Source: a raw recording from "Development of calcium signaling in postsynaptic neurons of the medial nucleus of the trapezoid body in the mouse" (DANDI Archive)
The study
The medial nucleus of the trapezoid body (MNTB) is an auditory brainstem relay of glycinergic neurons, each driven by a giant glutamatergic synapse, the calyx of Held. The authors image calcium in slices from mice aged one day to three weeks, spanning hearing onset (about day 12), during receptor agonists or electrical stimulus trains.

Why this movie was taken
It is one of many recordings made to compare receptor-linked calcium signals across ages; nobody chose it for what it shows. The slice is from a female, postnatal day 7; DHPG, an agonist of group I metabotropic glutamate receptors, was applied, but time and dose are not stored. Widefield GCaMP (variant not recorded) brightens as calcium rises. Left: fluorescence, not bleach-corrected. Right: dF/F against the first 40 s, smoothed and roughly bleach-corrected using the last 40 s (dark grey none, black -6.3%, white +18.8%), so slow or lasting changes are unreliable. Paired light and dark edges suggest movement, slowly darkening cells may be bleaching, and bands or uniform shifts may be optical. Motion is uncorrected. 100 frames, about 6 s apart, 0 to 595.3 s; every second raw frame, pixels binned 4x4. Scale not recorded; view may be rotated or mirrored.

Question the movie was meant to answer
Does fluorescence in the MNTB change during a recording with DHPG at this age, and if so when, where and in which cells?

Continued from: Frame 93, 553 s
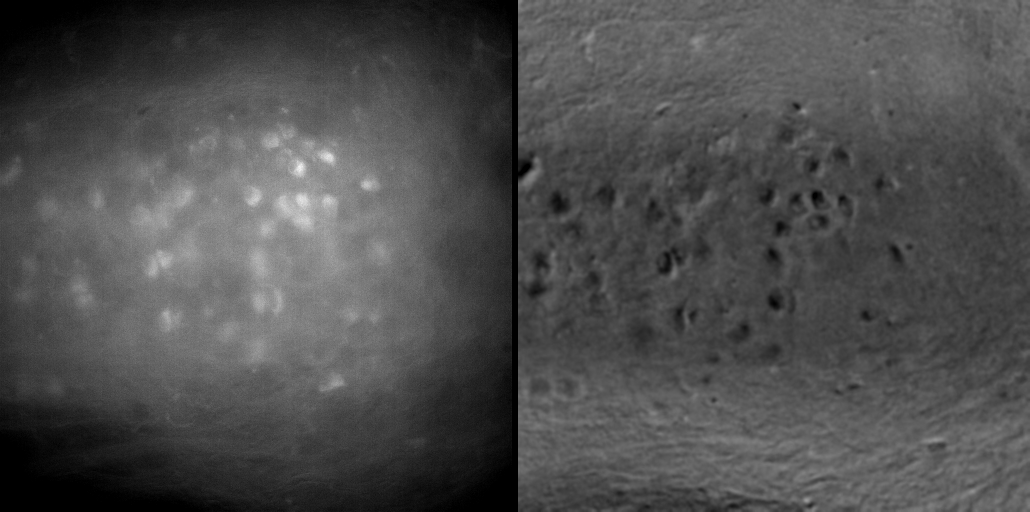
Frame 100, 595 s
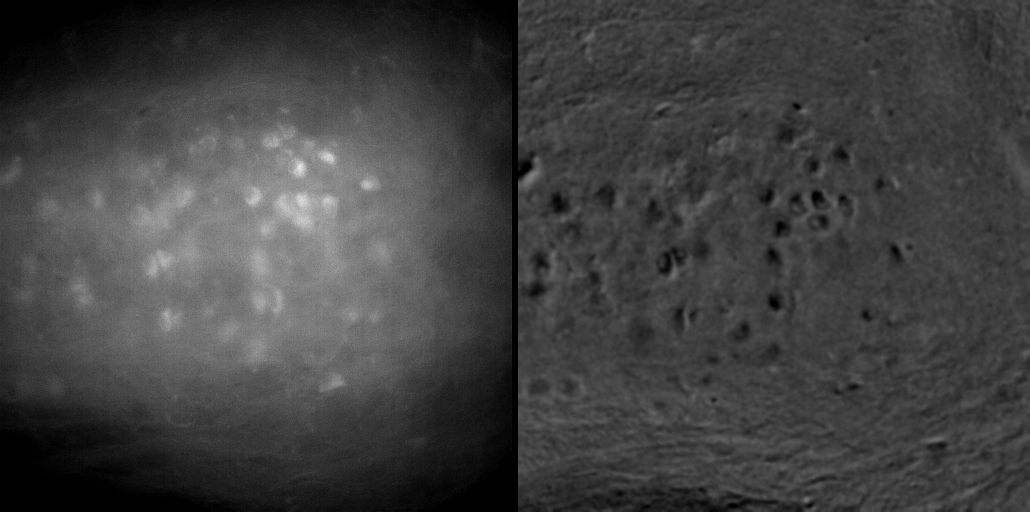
The MNTB principal neurons end the recording without a calcium rise of their own: through 595 s the same somata stay slightly below reference and none flashes or recovers. The flanking tissue loses its glow by 559 s, regains it at 565 s, loses it by 571 s and lifts weakly at 589 s. Fibre tracts on both sides change together within about 6 s while the somatic pattern holds, which again fits changing light better than axons or glia. The two flanking spots still stand about 2% above their surroundings, some two-thirds of their peak, and the faint bodies beside the bright cluster keep a smaller remnant, so their gain receded only partly.

Across the movie, the main change was a reversible, tissue-wide rise from about 132 s, at plateau by about 250 s and gone by about 440 s. Its timing suggests drug perfusion, but nearly even brightening of nucleus and flanks does not show which cells, if any, raised their calcium. Principal neurons added nothing detectable to it, perhaps because group I receptors couple weakly to somatic calcium here. Brief transients between sampled frames could be missed, so this is no proof that these receptors are silent.

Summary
MNTB principal neurons are glycinergic relay cells, normally driven by the calyx of Held through ionotropic glutamate receptors. DHPG instead activates group I mGluRs, which MNTB neurons carry mainly on their postsynaptic membrane (PMC7674593); in other neurons these release stored calcium through Gq and IP3 or promote calcium entry. Here, GCaMP marks a few dozen probable principal neurons.

The main event is a reversible, tissue-wide rise. The nucleus leaves baseline at about 132 s, reaches 4.5% by 150 s and 7 to 7.5% from about 250 to 313 s, falls from 319 s and is back by about 440 s. Neuropil, flanks and bright somata share it. The somata stay above reference through it but lag the neuropil, so none shows a calcium rise of its own; they end about 2% below reference, probably from bleaching and drift.

Fainter cells behave differently. Two flanking spots and faint bodies beside the bright cluster gain from about 200 s, peak near 331 to 343 s and recede only partly by 595 s. One dim marginal cell darkens at 42 to 54 s, brightens briefly at 259 s and jumps back at 475 s. A separate, faster glow of both flanks recurs throughout, probably from changing light.

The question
Yes, fluorescence changes, and probably in step with DHPG, but a calcium response is not established. The rise from 132 s and fall from 319 s match, within seconds to tens of seconds, those in other P7 recordings with DHPG, which suggests a shared perfusion schedule; a P21 recording with DHPG lacks such a window. The rise fills nucleus and fibre tracts, gives similar absolute light to both and favours no labelled soma. Diffuse calcium in neuropil or glia, or an optical effect of the drug solution, would fit. The slow bleaching correction cannot create so abrupt an onset. Principal neurons show no detectable extra somatic response. The best cellular candidates are the faint bodies and flanking spots, whose gains lag the rise by about a minute.

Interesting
1. The tissue-wide rise could be receptor-driven calcium in neuropil and glia, or light from the drug solution. A recording from the same animal, in a run that also tests mGluR blockers, rises in two separate windows, but when the blockers were present is not stored. Confidence in the timing is high and in the cause low. DHPG on unlabelled slices, timed blockers and a calcium-insensitive reference label would decide it.

2. The faint cells gain while bright somata nearby do not. Astrocytes or weakly expressing neurons might respond selectively; in the olfactory bulb nearly all astrocytes respond to DHPG at P7 to P10, and fewer do by P19 to P26 (PMC13522448). Confidence is low, because refocusing could contribute and the gain only partly reverses. An astrocyte marker and z-stacks would test it.

3. One marginal cell changes brightness in steps, alone and out of phase with the field. Spontaneous switching between calcium levels is probable, but movement within the tissue is possible. Faster confocal imaging would separate them.

4. The brightest somata cluster in one part of the nucleus at 0 s. This could mark regional differences in resting calcium or maturation, perhaps along the tonotopic axis, but expression or depth is at least as likely. Registering several slices to that axis and calibrating GCaMP in each cell would test it.

